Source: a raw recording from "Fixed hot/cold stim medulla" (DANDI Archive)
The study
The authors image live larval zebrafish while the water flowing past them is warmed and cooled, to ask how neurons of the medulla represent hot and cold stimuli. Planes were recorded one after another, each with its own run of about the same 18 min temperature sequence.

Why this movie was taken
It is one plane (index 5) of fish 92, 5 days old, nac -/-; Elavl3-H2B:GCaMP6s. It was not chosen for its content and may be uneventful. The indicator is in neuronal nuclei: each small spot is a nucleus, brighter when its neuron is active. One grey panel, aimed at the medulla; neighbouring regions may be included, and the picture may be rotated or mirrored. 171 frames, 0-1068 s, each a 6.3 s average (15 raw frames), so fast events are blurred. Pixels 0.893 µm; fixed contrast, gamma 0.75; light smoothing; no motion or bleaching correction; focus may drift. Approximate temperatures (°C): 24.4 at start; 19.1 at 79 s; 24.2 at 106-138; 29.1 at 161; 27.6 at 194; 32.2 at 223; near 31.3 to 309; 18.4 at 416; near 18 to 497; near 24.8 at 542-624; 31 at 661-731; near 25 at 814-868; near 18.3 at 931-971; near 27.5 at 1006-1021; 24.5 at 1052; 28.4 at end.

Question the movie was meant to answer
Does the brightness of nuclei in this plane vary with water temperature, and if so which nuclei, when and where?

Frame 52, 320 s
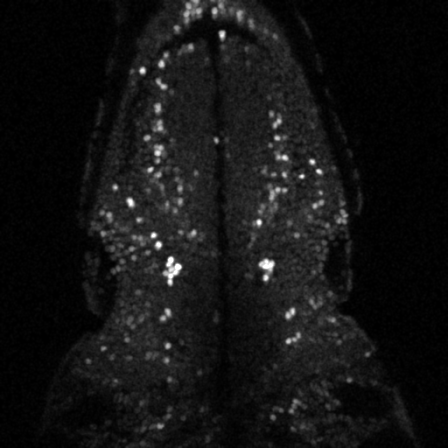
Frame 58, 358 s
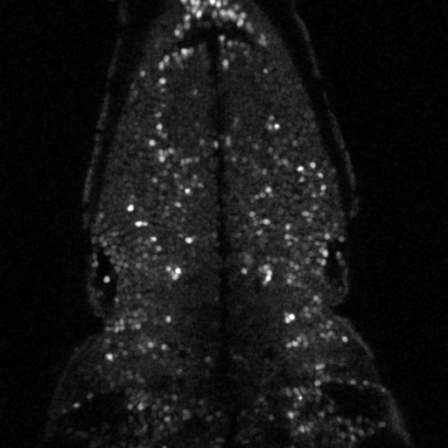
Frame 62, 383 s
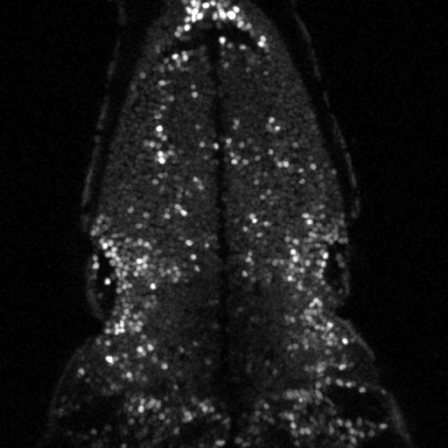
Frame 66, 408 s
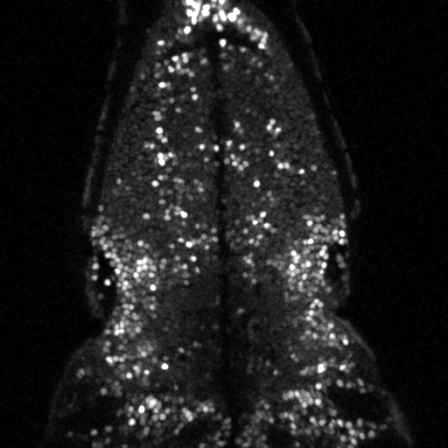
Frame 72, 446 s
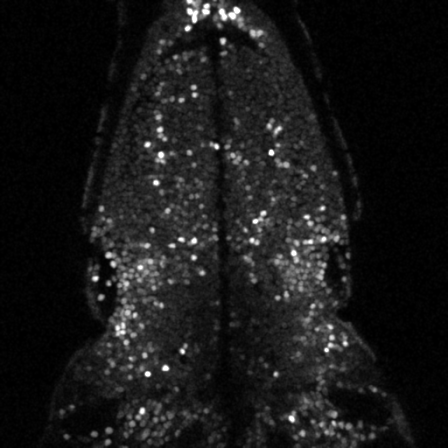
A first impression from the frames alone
A single lateral neuron turns on late in both heat plateaus and stays bright well into cooling, across the plane change. Seen: the spot is not conspicuous at heat onset (214 s; 660-666 s). It is bright by 239 s and 697 s, stays bright through both plateaus, and remains bright as the water cools (320-364 s; 760-792 s), fading by about 383 s and 823 s. Its position stays almost constant while the columns around it disappear, with only a small lengthwise slide like that of the tissue. It is therefore one of the few heat-related spots that does not vanish with the plane shift. Inference: it may be a slow heat integrator or a persistent 'has been hot' signal that outlasts the stimulus, which would be useful for thermal history in navigation. Alternatives: two different nuclei stacked in depth, or slow nuclear calcium clearance.

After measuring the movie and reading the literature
"Persistent heat neuron" is probably two stacked nuclei
A spot in a zebrafish hindbrain that seemed to be one nerve cell staying bright long after the water began to cool is more likely two neighbouring cells, one replacing the other as the tissue shifts through the focal plane when the temperature changes.

The test that would settle this, matching the spot to a z-stack of the same fish, could not be run. What follows is a likely identification, not a proof.

The first reader saw one lateral spot that lights late in each warm plateau, stays lit into cooling and survives the change of focal plane. The timing is real in 2 of 2 cycles. The single-cell reading is not supported.

Heat and plane change go together here: hot frames match each other at 0.83-0.85 but the neutral or cold frames at only about 0.2, so largely different nuclei are in focus. Two nuclei in the hot plane, A and B1, are dark when that plane first appears and brighten over the next 20-60 s. They are not alone: 35 of 192 and 20 of 143 peaks do so, 9 at matching places in both cycles. Part of the second-cycle rise may be focus settling.

At cooling, A is lost. The spot that continues starts at B1, becomes elongated, and ends several pixels away as B2. Its jump exceeds the local tissue slide by 3.2 and 3.4 pixels in the two cycles. The same test on every bright spot that could be followed gave an excess above 2.5 pixels for 13 of 26 across a plane change and 2 of 126 where there was none. Continuity of a bright spot is therefore not evidence of identity in this movie. A mixture of two fixed templates also fits the 6 transition frames better than one moving spot, though it is the more flexible model.

Several results go the other way. Half of the spots (13 of 26) kept pace with the tissue. Some of the excess shifts share a direction, which tilt could produce. B1 and B2 are less than a nucleus apart. The display is saturated, which could hide a decay. B2's place also glowed (0.35-0.43) during the first cooling, before any heat, so even its link to recent heat is doubtful. I put two nuclei at about 72%.

Averaging could contribute: each frame pools 15 raw frames of an uncorrected single plane, so a jump within a frame would itself make a double or elongated spot, from one cell or two. The mechanism, heat moving tissue, is inferred from timing.

In the one movie from another fish with steady focus, 1 of 303 peaks, a dim one, met the criterion, against a shuffled maximum of 2; that shows no such class but cannot exclude it. The nearest opened paper, PMC7318612, describes false activity from axial motion in mouse cortex; only this instance is new. No source paper was found.

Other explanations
1. One nucleus, tilted or slid, truly active into cooling: about 18%. For: unbroken track, adjacent peaks, same-direction excess in several spots. Against: surrounding texture replaced; spots in the same transition have excess from -3.3 to +3.9 px; mixture fits better. 
2. One nucleus with slow calcium clearance: about 6%. For: the display is saturated at f52-60 and around f122-128, so a decay could be hidden, and brightening could be refocusing. Against: the same identity evidence; the spot is still 0.79 about 57 s after cooling begins (f60). H2B:GCaMP6s clearance was not measured here. 
3. Focus alone with no temperature-related activity: about 4%. Against: A and B1 are dark with the hot plane already in view; at B2's place signal is only 0.01-0.06 at f66-102 in planes of similar texture. Not heat-specific, though: 0.35-0.43 at f9-13, during the first cooling, without prior heat.

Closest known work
Nearest opened: PMC7318612 (passages). Same: axial shifts of several microns in single-plane two-photon imaging create false, behaviour-locked activity. Differs: mouse synapses and locomotion; there the signal is modulated, here one nucleus seems to replace another during thermal stimulation. Left as new: only this instance. 
PMC4244806 (passages): nuclear GCaMP3 half-decay about 2 s in cultured cells; states that H2B kinetics had not been thoroughly characterised. Different probe, so it does not settle rival 2. 
Recalled, not found or opened: Haesemeyer and colleagues 2018, fast and slow heat ON/OFF types in larval zebrafish hindbrain; a lead only.

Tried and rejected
Rigid whole-image registration and direct hot-to-cool texture registration (r about 0.2) do not bridge the planes, so slide was accumulated stepwise. Skin-edge registration was inconsistent (dy -1.8, +2.6) and unused. In a check raw spot displacement was median +3 px (16 survivors of 121) and +5 (9 of 123), against texture +3.4 and +3.3: this went against a B-specific jump and prompted a check, where median excess was -0.03 px in cycle 1 but +1.64 in cycle 2. One-Gaussian fits failed late in cooling, and two-Gaussian fits near f54-56 and f124-125 are unreliable. In a check some template shifts reached the edge of the search grid, so the mixture result is supporting only.

